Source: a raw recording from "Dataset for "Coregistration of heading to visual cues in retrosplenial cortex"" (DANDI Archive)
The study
The authors image calcium activity in posterior dysgranular retrosplenial cortex of awake, head-fixed mice inside a round, air-floated chamber with visual cues on its wall, to ask how this cortex relates the sense of heading to visual landmarks.

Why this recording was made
It is one of many sessions and was not chosen for what it shows. A motor turns wall and floor around a male mouse (SKKS100); the wall pattern of stars and bars repeats every 180 degrees. Excitatory neurons express GCaMP6s (Slc17a7-Cre transgenic; brighter when calcium rises with firing). Single two-photon fluorescence panel, 1.36 µm per pixel, about 650 µm across. The clip covers 0 to 59.6 s of the first rotation block: 150 frames, 0.4 s apart, each an average of 4 raw frames. Timing assumes 10 raw frames/s as in the paper; the file states about 20. Heading starts at 213 degrees and changes about 20 degrees per second; full turns end at 17.9, 35.6 and 53.4 s. Cue positions and the exact lighting are not given. Sideways motion was corrected, focus shifts remain; light smoothing, fixed contrast; the picture may be rotated or mirrored.

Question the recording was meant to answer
Does the activity of individual neurons vary with heading relative to the chamber and its repeating visual pattern, and if so, how?

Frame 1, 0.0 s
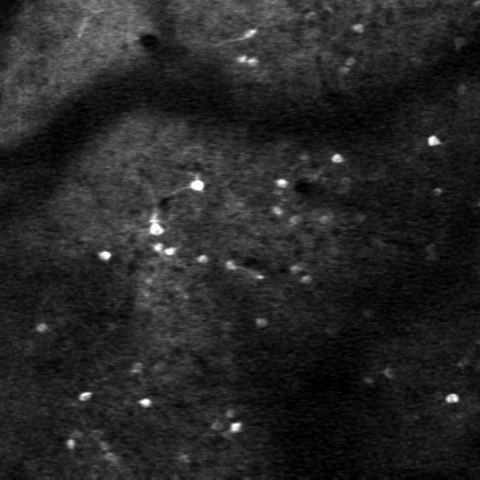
Excitatory neurons of the dysgranular retrosplenial cortex are being filmed in an awake mouse. This area receives visual and head-direction input, and other work links it to anchoring the sense of heading to landmarks. When a neuron fires, calcium enters and GCaMP6s brightens within a fraction of a second, then fades over a second or more, so at 20 degrees per second each response is smeared over tens of degrees of heading. The rotation tests what drives each cell: one following the repeating wall pattern should respond twice per turn, 180 degrees apart, whereas one following a unique heading should respond once.

At this moment a few dozen scattered cell bodies stand out from a dim felt of dendrites and axons, the neuropil. Two of the brightest show attached processes, probably dendrites, and one cell near the edge has a darker centre, as expected when the indicator stays out of the nucleus. Most other neurons are probably present but too dim to see. Blood vessels carry no indicator: a large one, probably at the surface, shadows a broad band of tissue, and smaller ones leave dark spots. One frame cannot separate recent firing from high resting calcium or strong expression, so the bright cells are not yet evidence of tuning to 213 degrees.

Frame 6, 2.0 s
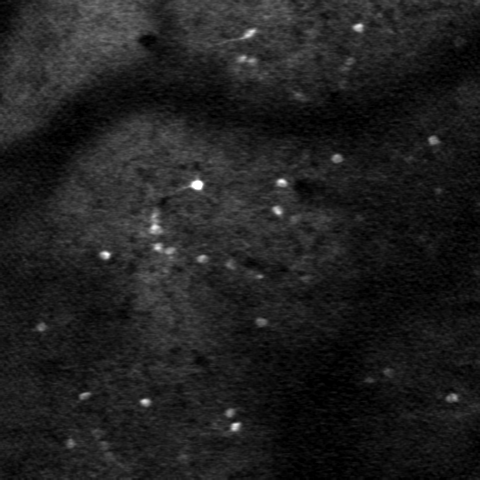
Many neurons that were bright at the start are now losing signal, probably because their firing slowed or stopped and GCaMP6s is releasing calcium over a second or more. The cell with the upright process fades steadily, as do several cells scattered toward the edges of the field. Part of their initial brightness was therefore probably recent activity rather than strong expression alone. The neuropil dims by about 15% too, so falling shared activity, or less collected light, may contribute.

A few neurons move the opposite way: the lower of two beside a small vessel and one beyond the large vessel are clearly brighter by 1.2 s, and the dim partner of a still-bright cell rises later. The brightest neuron seems not to change, but it fills the top of the display range, which would hide a moderate rise or fall.

Some faint cells and processes vanish, yet the pattern of small vessels and neuropil stays much the same, so focus probably plays only a small part. Heading has changed by only about 40 degrees; these opposing changes fit different heading preferences, but also spontaneous firing or a response to rotation onset.

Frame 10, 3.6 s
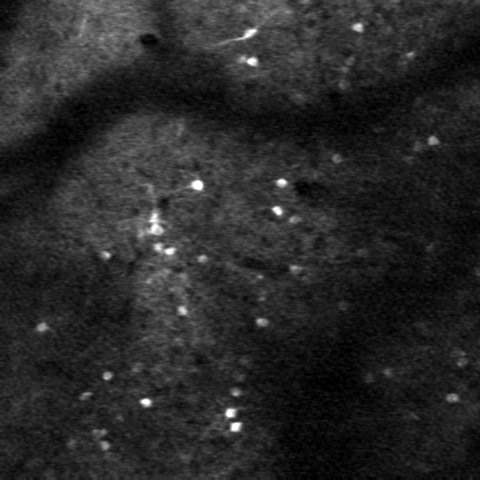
A new group of neurons is recruited, most of it within 0.8 s. The cell with the upright process re-brightens at 3.2 s along with its process, and the dimmer cell of a close pair near the lower edge rises too, as does the lower vessel-side neuron. By 3.6 s, one cell of a dim pair beyond the large vessel, a neighbour of the upright cell and several previously invisible cell bodies light up. GCaMP6s rises this fast when neurons fire, probably in short bursts.

The neuropil brightens as well, by roughly a quarter since 2.4 s, suggesting that many axons and dendrites are active together, perhaps through shared visual input or a change in arousal. Finer processes also appear, so a focus shift may add to this. Still, the upright cell, its process and the small vessels keep their outlines through the rise, and one neuron near the upright cell goes on fading, so focus alone is unlikely.

The upright cell's fade and recovery span only about 65 degrees of rotation, too close for a simple 180-degree repeat; stable tuning needs repeated turns.

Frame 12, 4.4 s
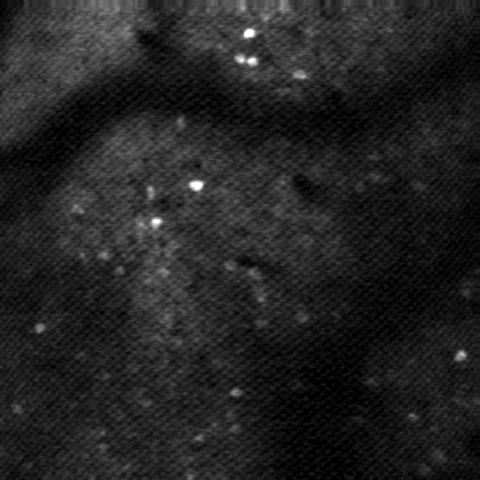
The brain has probably moved along the optical axis, so a different depth of cortex is now in focus. Between 3.6 and 4.4 s, most neurons below the large vessel fade or vanish, including the close pair near the lower edge and the two beside a small vessel. GCaMP6s usually releases calcium too slowly for so many bright cells to darken within 0.8 s. The cell beyond the large vessel loses its long process, the upright cell's dendrite becomes an isolated fragment, and vessels change cross-section. Other cell bodies appear, probably neurons from the neighbouring depth.

A running or posture change could shift brain tissue this way, though the mouse's behaviour is not visible. Any firing change during this 16-degree rotation is therefore hidden.

The vessel and neuropil pattern had held almost steady until 3.6 s and changes only now. The earlier rises and falls therefore remain candidate calcium signals, though one pass does not establish heading preference, and the same cells cannot be followed further here.

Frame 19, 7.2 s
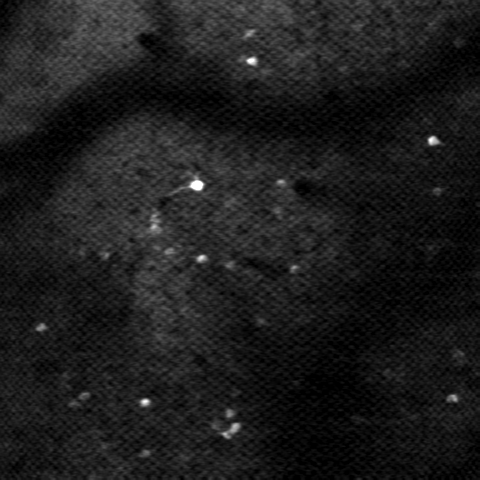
The brain is probably moving back toward its earlier depth, bringing a different set of neurons into focus. Around 5.2 s, the group near the lower edge and cells beside the small vessels return almost together. The upright cell becomes a chain of spots, as if the plane now grazes its body or process, so its dimming need not mean less firing. Depth wavers at 5.6 s, then the same structures stay visible from 6.4 to 7.2 s. The brightest neuron shows its thin processes again, probably dendrites, reaching toward the upright cell and away from it, as it did at the start.

One change may be a real calcium signal. A neuron far to one side, below the large vessel, climbs steadily from 5.2 s to about twice that level by 6.8 s, in an unchanged outline. It is then brighter than at 2 to 3.6 s, before the shift, so returning to focus does not fully explain the rise. The outermost bright cell beyond the vessel dims from 6.0 s, but it had brightened as the plane moved away, so its fall probably follows the return. One pass of about 40 degrees cannot show tuning.

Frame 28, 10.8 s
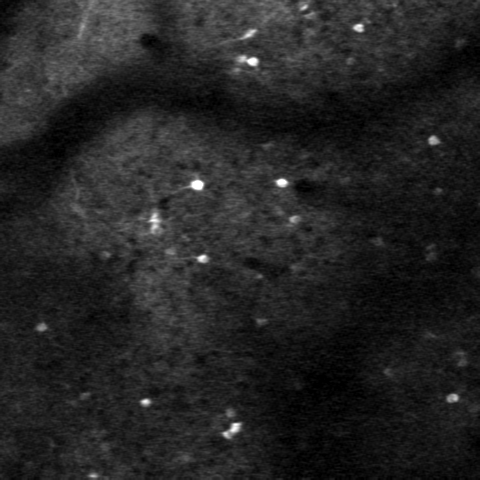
The upper neuron beside a small vessel gives the clearest candidate calcium response so far: faint at 7.2 s, it brightens by 8.0 s, is strong by 9.6 s and stays bright to 10.8 s while depth shifts around it. It is not the lower vessel-side cell that brightened by 1.2 s; it was already bright from the start until the shift at 4.4 s. The wall pattern has just repeated, since the half turn falls near 9 s, so renewed firing at the same view is possible, but its return to the earlier depth could contribute and more turns are needed.

Focus probably explains much of the rest. Around 8.4 to 8.8 s the brightest neuron's dendrites stand out while cells beyond the large vessel and near the lower edge dim. By 10.8 s those dendrites thin, other cells brighten, the upright cell fills out, and the cell beyond the large vessel regains its long process, as at 3.6 s. The plane has probably returned near that depth, although a shared burst of activity could add to the late brightening.

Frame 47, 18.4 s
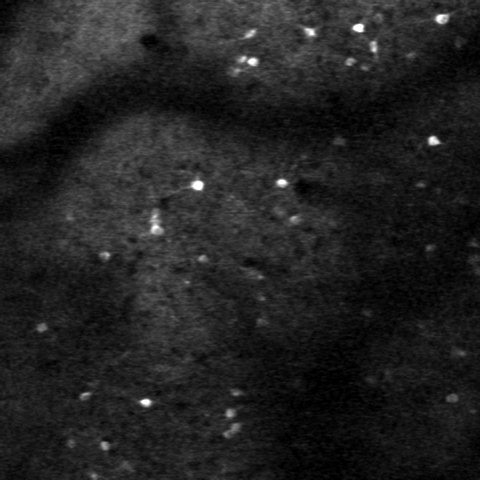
Different neurons fire as the mouse completes its first full turn at 17.9 s, and the depth is steadier than before. The neuron far to one side gives a clear candidate burst: after fading since about 9 s, it more than doubles between 12.8 and 13.6 s in an unchanged outline while almost no other cell changes, then stays bright. It was also bright at the start and near 6.8 s, so its rises are not half a turn apart.

The upright cell probably fires too. Its body, with a darker nucleus, and its process keep their shape while it brightens, most sharply at 15.6 s, then fades over the next 2 to 3 s at a pace suited to GCaMP6s. The neuron nearest the upright cell's base stays bright until 13.2 s, then dims over about 5 s in an unchanged place, probably as its firing declines.

Beyond the large vessel, several bodies appear progressively, while near the lower edge the close pair fades after 16.0 s and adjacent cells brighten. Slow drift could add to this.

The neuron beside the small vessel remains bright at every time sampled, through nearly half a turn. Lacking a clear fall, it weakens the 10.8 s suggestion of a response that repeats with the pattern.

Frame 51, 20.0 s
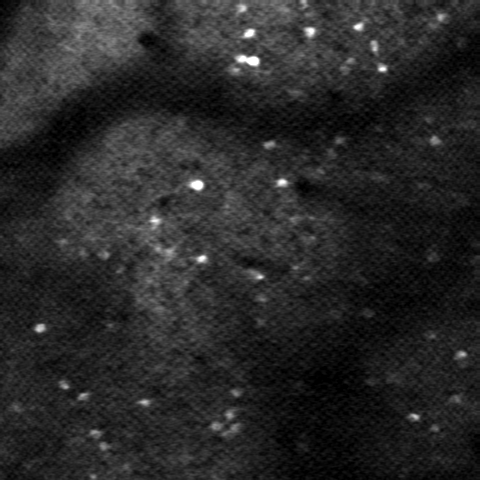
The imaged depth of cortex shifts again just after the first turn, so most of this turnover is probably not a change in firing. By 19.2 s the brightest neuron's dendrite has disappeared while its body stays bright, and the upright cell has shrunk to a fragment, much as at 4.4 s. Cells near the lower edge dim together, while other bodies appear in several regions.

Some later rises are better candidates for calcium signals. The upper neuron beside the small vessel dims by 19.2 s, then recovers by 20.0 s although the dendrite has not returned. It was the lower vessel-side cell that rose at 1.2 s, and that one is now almost invisible, so this recovery repeats no earlier response; because the dip coincides with the depth shift, it is weak evidence for tuning. A neuron below the brightest cell and one beyond the large vessel also brighten markedly by 20.0 s, as GCaMP6s would after a burst. Yet new processes emerge below the upright cell meanwhile, so the plane may still be drifting.

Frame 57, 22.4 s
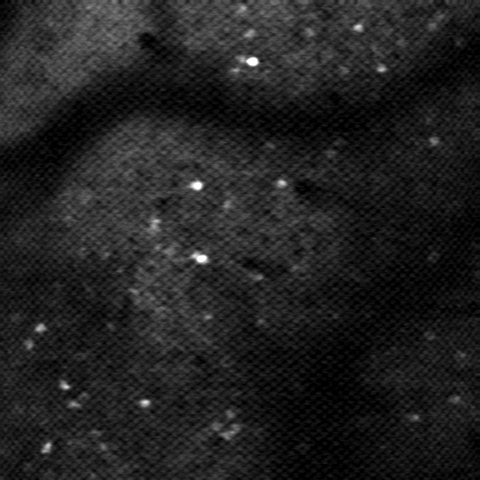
One neuron, the cell below the brightest one, gives the best case for real firing here: it keeps climbing until about 20.8 s and then stays bright through 22.4 s, while most cells around it dim. A simple loss of focus or light would lower it too, so sustained firing probably keeps its calcium high, although a focus shift could also have centred its body in the plane.

Both vessel-side neurons, the partner in the close pair beyond the large vessel and several neighbours of that pair fade, mostly after 21.2 s. GCaMP6s decay after a burst would fit this pace, but the neuropil dims as well, so lower population activity or less collected light may contribute.

Toward one lower corner, cells exchange prominence with close neighbours: one dims as the cell beside it appears, and another brightens around 21.6 s. A slight depth drift probably explains part of this. With about 48 degrees covered, none of these changes establishes tuning.

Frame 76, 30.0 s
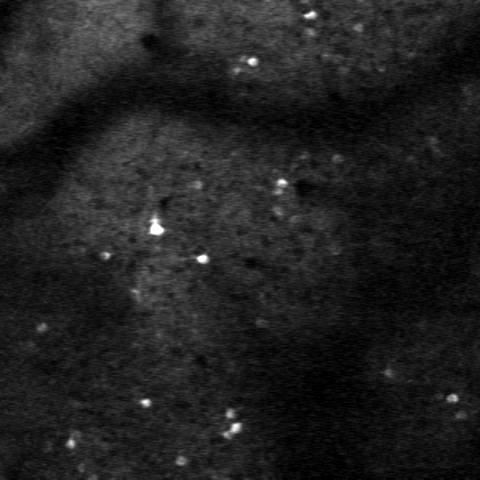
The upright neuron probably fires a strong burst here, the clearest candidate yet, because its body was already in the imaged plane. By 26.4 s the cell shows a soma with a darker centre where the nucleus excludes GCaMP6s. It is dim at 27.6 s and nearly twice as bright at 28.0 s with the same outline, while almost no other cell changes in that step; it then stays very bright to 30.0 s. Near 10.8 s, almost one turn earlier, it filled out only weakly, and its strongest earlier brightening, near 16 s, came more than 100 degrees of heading away, so a once-per-turn response finds little support.

The plane has left the depth reached at 19.2 s: it returns mostly between 26 and 28 s, as small vessels become rounder. Cells near the lower edge rise soon afterwards, by 28.8 s, and one vessel-side neuron from 28.0 s; shared activity or the returning depth could explain these.

The long-bright neuron with the dendrites declines smoothly from about 26 s and is faint by 29.6 s, while the cell below it stays bright. That pace suits GCaMP6s clearing after firing stops, although it begins as the plane moves; its earlier steadiness was therefore not expression alone.

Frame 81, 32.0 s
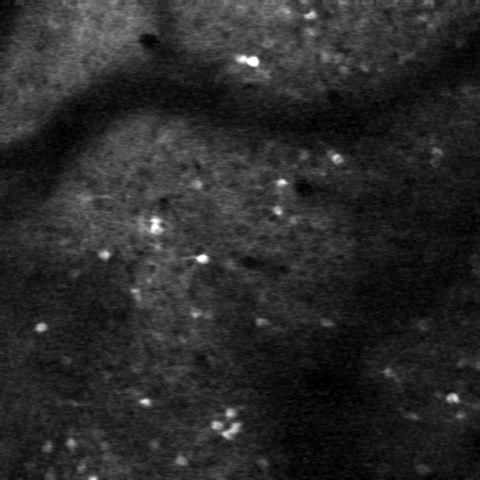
Two neurons probably increase their firing before another depth shift obscures the picture. One lies below the bright vessel-side cell and strengthens step by step from 30.0 to 31.6 s. The other, between that vessel and the large one, rises mainly after 30.8 s and shows a ring of GCaMP6s around a darker nucleus. Gradual drift could contribute, since a previously faint cell also joins the lower-edge group. However, the outline of the upright cell and the pattern of small vessels and neuropil hold steady through 31.6 s, which favours calcium for at least part of these rises. The upright cell itself is too bright in the display for a moderate change to show.

By 32.0 s the plane has probably moved: within 0.4 s the upright cell becomes two dimmer spots, too abrupt a change for GCaMP6s decay alone. Its burst therefore cannot be given an end point or a heading width. The pair beyond the large vessel brightens in the same step, with more neuropil and faint cells, so focus or a shared burst could explain it.

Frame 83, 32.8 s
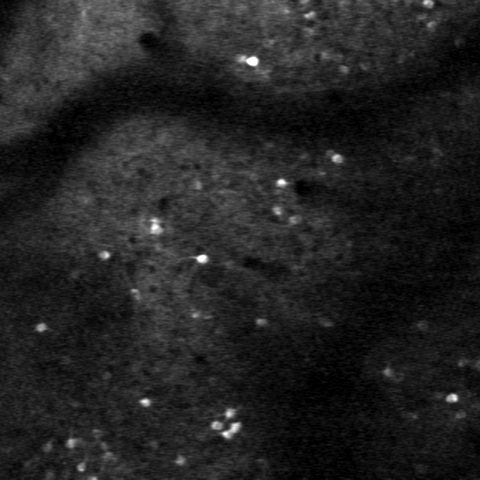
The cortex probably stays at the depth it reached at 32.0 s and drifts a little further, because the upright cell remains split into two spots and dims only slightly. This supports the earlier reading that a plane shift, rather than calcium decay, cut its body apart.

The pair beyond the large vessel now behaves differently in its two cells: the dimmer partner fades step by step while its neighbour stays very bright. Decay of GCaMP6s after a short burst fits that, but so does the partner slipping out of focus, and the neighbour may be too bright to show a small fall. Faint cells farther beyond the vessel, one beside the lower vessel-side neuron and one near a lower corner become clearer by 32.4 s, probably mostly through the drift.

The neuropil dims broadly by 32.8 s, so the brightening at 32.0 s was brief. Less shared input or less collected light could explain it. Sixteen degrees of rotation add no test of tuning.

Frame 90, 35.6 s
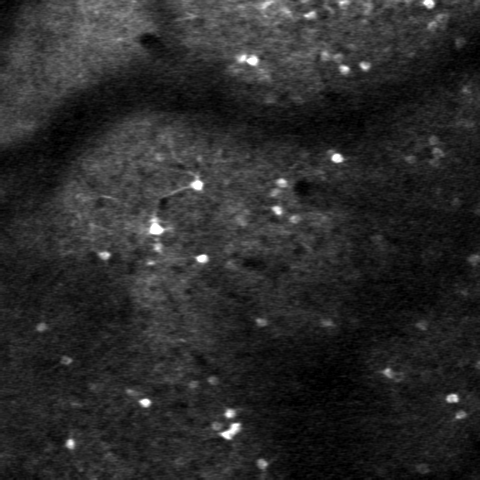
The long-bright neuron with the dendrites returns abruptly, which rules out cell loss or bleaching as the reason it faded after 26 s. Its body stays faint in place until 35.2 s, then blazes within 0.4 s, with a dendrite lit all the way toward the upright cell. A burst could do this, since GCaMP6s rises that fast and spikes carry calcium into dendrites, but the plane may also have moved: the upright cell re-forms as one triangular body by 35.2 s, and bodies beyond the large vessel appear from 34.4 s.

Its return is part of a wider event. Neuropil and most cells dim together to about 33.6 s; then, between 34.8 and 35.6 s, the neuropil and nearly a third of the cells brighten and almost none dim. The lower vessel-side neuron roughly triples. A shift between depths should lose about as many cells as it gains, so shared activity is likely to contribute, perhaps through arousal or visual drive. The upper vessel-side neuron keeps fading to 35.2 s and recovers only partly, so it may really have fired less.

The second turn ends here, back at the starting heading, where the dendrite-bearing cell was also bright. However, it stayed bright through most of the first turn, so this is not evidence of heading tuning.

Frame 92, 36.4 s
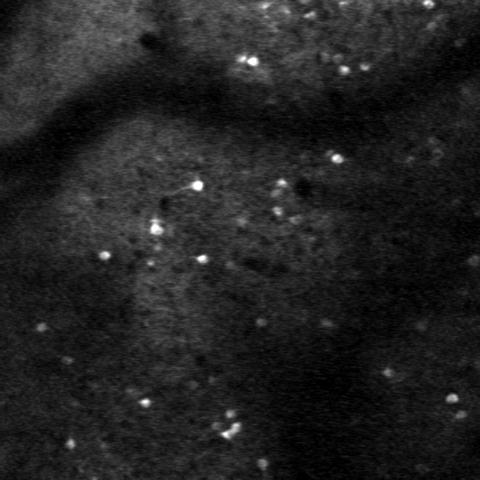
The brain probably keeps drifting slightly in depth after the second turn, and the dendrite-bearing neuron shows it best. Its body stays very bright, while the branch on its far side thins at 36.0 s and is gone by 36.4 s, and the dendrite toward the upright cell shortens and dims. Calcium is generally cleared faster from thin dendrites than from a soma, so decay after a burst could contribute. However, the upright cell loses its pointed sides and becomes rounder, and a cell toward the lower corner changes from a two-lobed outline to a dome, as if cut at a new level.

The neuropil and many cells dim together, which focus or falling shared activity could explain. One neuron below and to the side of the upright cell instead brightens slightly and fills out. The dendrite's brief visibility therefore gives only weak support for the burst suggested at 35.6 s, and 16 degrees of rotation add no tuning evidence.

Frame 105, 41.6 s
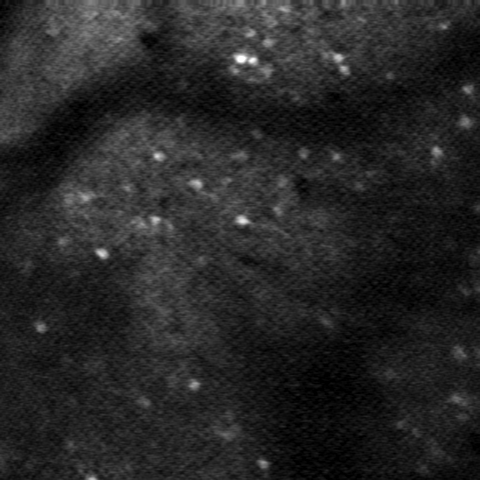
The cortex drifts slowly in depth, then moves abruptly after about 41 s. The dendrite-bearing neuron shows the slow phase: the dendrite toward the upright cell is gone by 39.2 s, and by 40.0 s a process, probably its far-side branch, emerges while the soma dims. A branch appearing as its soma fades favours focus over a calcium response, as suspected at 36.4 s. The upright cell fades over the same seconds, so reduced firing remains possible but cannot be separated from drift.

One neuron beyond the large vessel is the best candidate response: it rises from 37.6 s, about doubles between 38.0 and 38.8 s while its close neighbours barely change, and stays bright until the shift. The lower vessel-side neuron also climbs and is moderately bright from 39.6 to 41.2 s, about half a turn after its rise at 31.6 s, though it had peaked at 35.6 s in between.

By 41.6 s the lower-edge group, the cell below the dendrite-bearing one and the vessel-side neurons fade together, while bodies toward one side appear. A previously faint neuron between them brightens with a thin process, probably by entering focus, though a burst could add. This covers about 105 degrees, but the moving plane prevents a clean tuning test.

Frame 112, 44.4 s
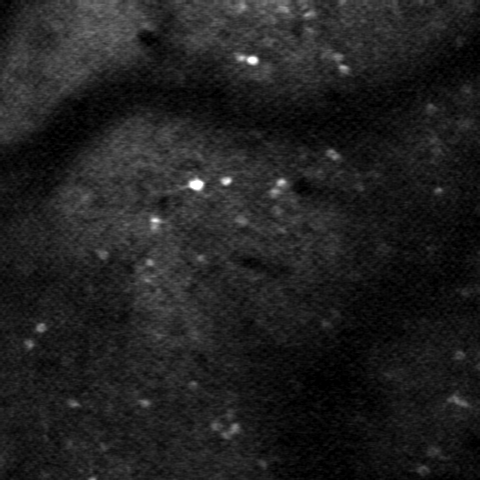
The dendrite-bearing neuron regains its strong signal, but probably at least partly because the plane is drifting back. Its soma grows steadily brighter from about 42.4 s, while the far-side branch seen at 41.6 to 42.0 s disappears and the process toward the upright cell emerges by 44.4 s. This reverses the earlier branch exchange, so focus explains much of it, although a burst could add calcium.

Its neighbour, about 40 µm away, is a better candidate for a response. It jumps from barely visible to bright by 42.0 s, holds to 43.6 s, then declines, a course that suits GCaMP6s after a short burst. Depth also changed at that step, however: the lower-edge group sharpened and the cell with a thin process began to fade.

Beyond the large vessel, one partner of the close pair brightens at 42.0 s and stays bright while the other declines, especially after 43.6 s, through differing activity or depth. The third turn is only now half complete, so neither response shows heading tuning.

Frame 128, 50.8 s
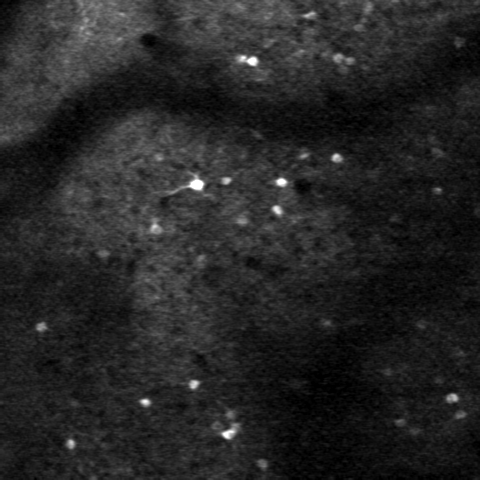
The lower vessel-side neuron probably fires a burst at the end of this interval. Its body is faintly in focus from 45.6 s and changes little until 50.0 s, then more than doubles by 50.8 s, mostly in the last 0.4 s, a rise fast enough for GCaMP6s. Its rise at 31.6 s came within a few tens of degrees of the same heading. However, it was also moderately bright at 39.6 to 41.2 s, near the intervening half turn, and it peaked at 35.6 s, so a once-per-turn response is not supported. A 180-degree repeat fits better, but not the 35.6 s peak.

Focus is still a rival explanation. The dendrite-bearing neuron nearly loses its process at 48.8 s, then shows several branches by 50.8 s, while the upright cell changes from a compact spot to a triangular body. Lower-edge cells brighten late too, through drift or shared activity, and the dim partner beyond the large vessel is somewhat brighter from 48.8 s.

The dendrite-bearing cell's close neighbour fades to less than half by 48.4 s and flickers up only briefly near 49 s. It is still visible although the plane has returned close to the depth where it was nearly invisible before 41.6 s, which supports its suspected earlier burst.

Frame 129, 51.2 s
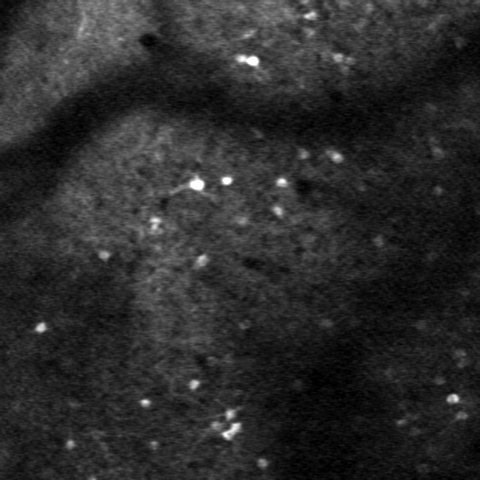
The cortex probably shifts abruptly in depth, interrupting the apparent burst of the lower vessel-side neuron. The upright cell's triangular body becomes two stacked spots within 0.4 s, much as at 32.0 s, while the dendrite-bearing neuron keeps a bright soma but its long dendrite shortens and blurs. Near the lower edge, the cell group changes outline and gains thin processes, and two bodies below the upright cell become clearer. The neuropil brightens as well, as it did in the shift at 32.0 s, so that brightening may come with the depth change or with shared activity. The lower vessel-side neuron dims by about a sixth, which GCaMP6s decay alone could produce, but because the plane is moving its burst cannot be given a reliable end.

The dendrite-bearing cell's close neighbour jumps from dim to very bright. Its earlier jump at 42.0 s came 9.2 s before, close to the 8.9 s half turn, which would suit a response to the repeating wall pattern. However, both jumps coincide with depth changes, so the cell may simply be re-entering focus; this weakens the support claimed at 50.8 s for its earlier burst.

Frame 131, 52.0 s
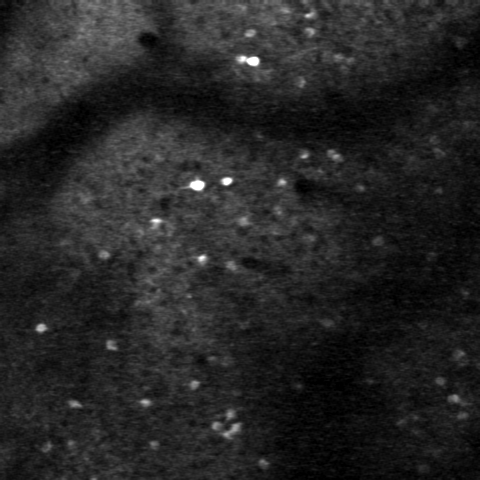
The cortex probably keeps moving in depth rather than settling after the jump at 51.2 s, so one layer of neurons slips out of focus as another enters. The upright cell loses its lower spot by 51.6 s and keeps only a cap, the dendrite-bearing neuron's process shrinks to a stub, and the lower-edge group loses its thin processes and dims into separate bodies. Meanwhile, a neuron toward one side appears at 51.6 s as a faint ring around a dark nucleus and becomes a brighter, open cup by 52.0 s. A burst could add calcium to it, but other bodies appear nearby and beyond the large vessel too, which favours focus.

Both vessel-side neurons dim, the lower one nearly to background, so its burst still has no measurable end. The dendrite-bearing cell's close neighbour stays very bright despite the drift: sustained calcium is possible, but so is its body becoming better centred. Sixteen degrees of rotation cannot test tuning.

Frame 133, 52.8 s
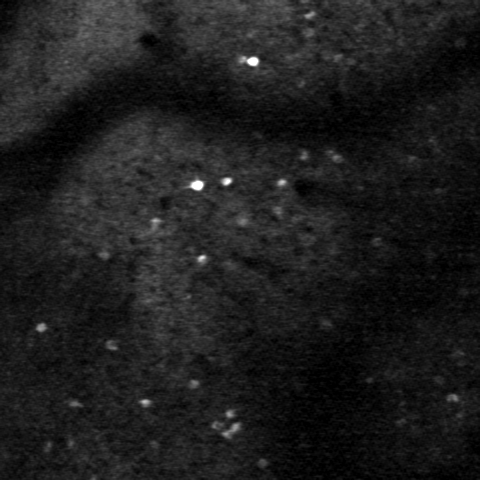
Calcium may be falling across many neurons, because cells and neuropil dim over 0.8 s and almost no cell brightens to replace them. The imaged depth is still moving, however. It passes its furthest point near 52.0 s and by 52.8 s is on its way back: the dendrite-bearing neuron's process lengthens at 52.4 s and shortens again, and a nearby vessel spot narrows and widens. The upright cell, the cup-shaped neuron and the dim partner beyond the large vessel become fainter. A plane sliding between layers would usually gain some cells as it lost others, so lower shared activity or less collected light may contribute, but focus remains a strong rival; the neuropil had also brightened as the plane moved out at 51.2 s.

The dimming is uneven: the cell below the dendrite-bearing neuron, one beside the small vessel and one near the lower edge nearly hold their signal, perhaps through continued firing or high resting calcium. The dendrite-bearing cell's close neighbour weakens modestly, as GCaMP6s would soon after a burst, but the general dimming makes this weak support. Sixteen degrees of rotation add no tuning test.

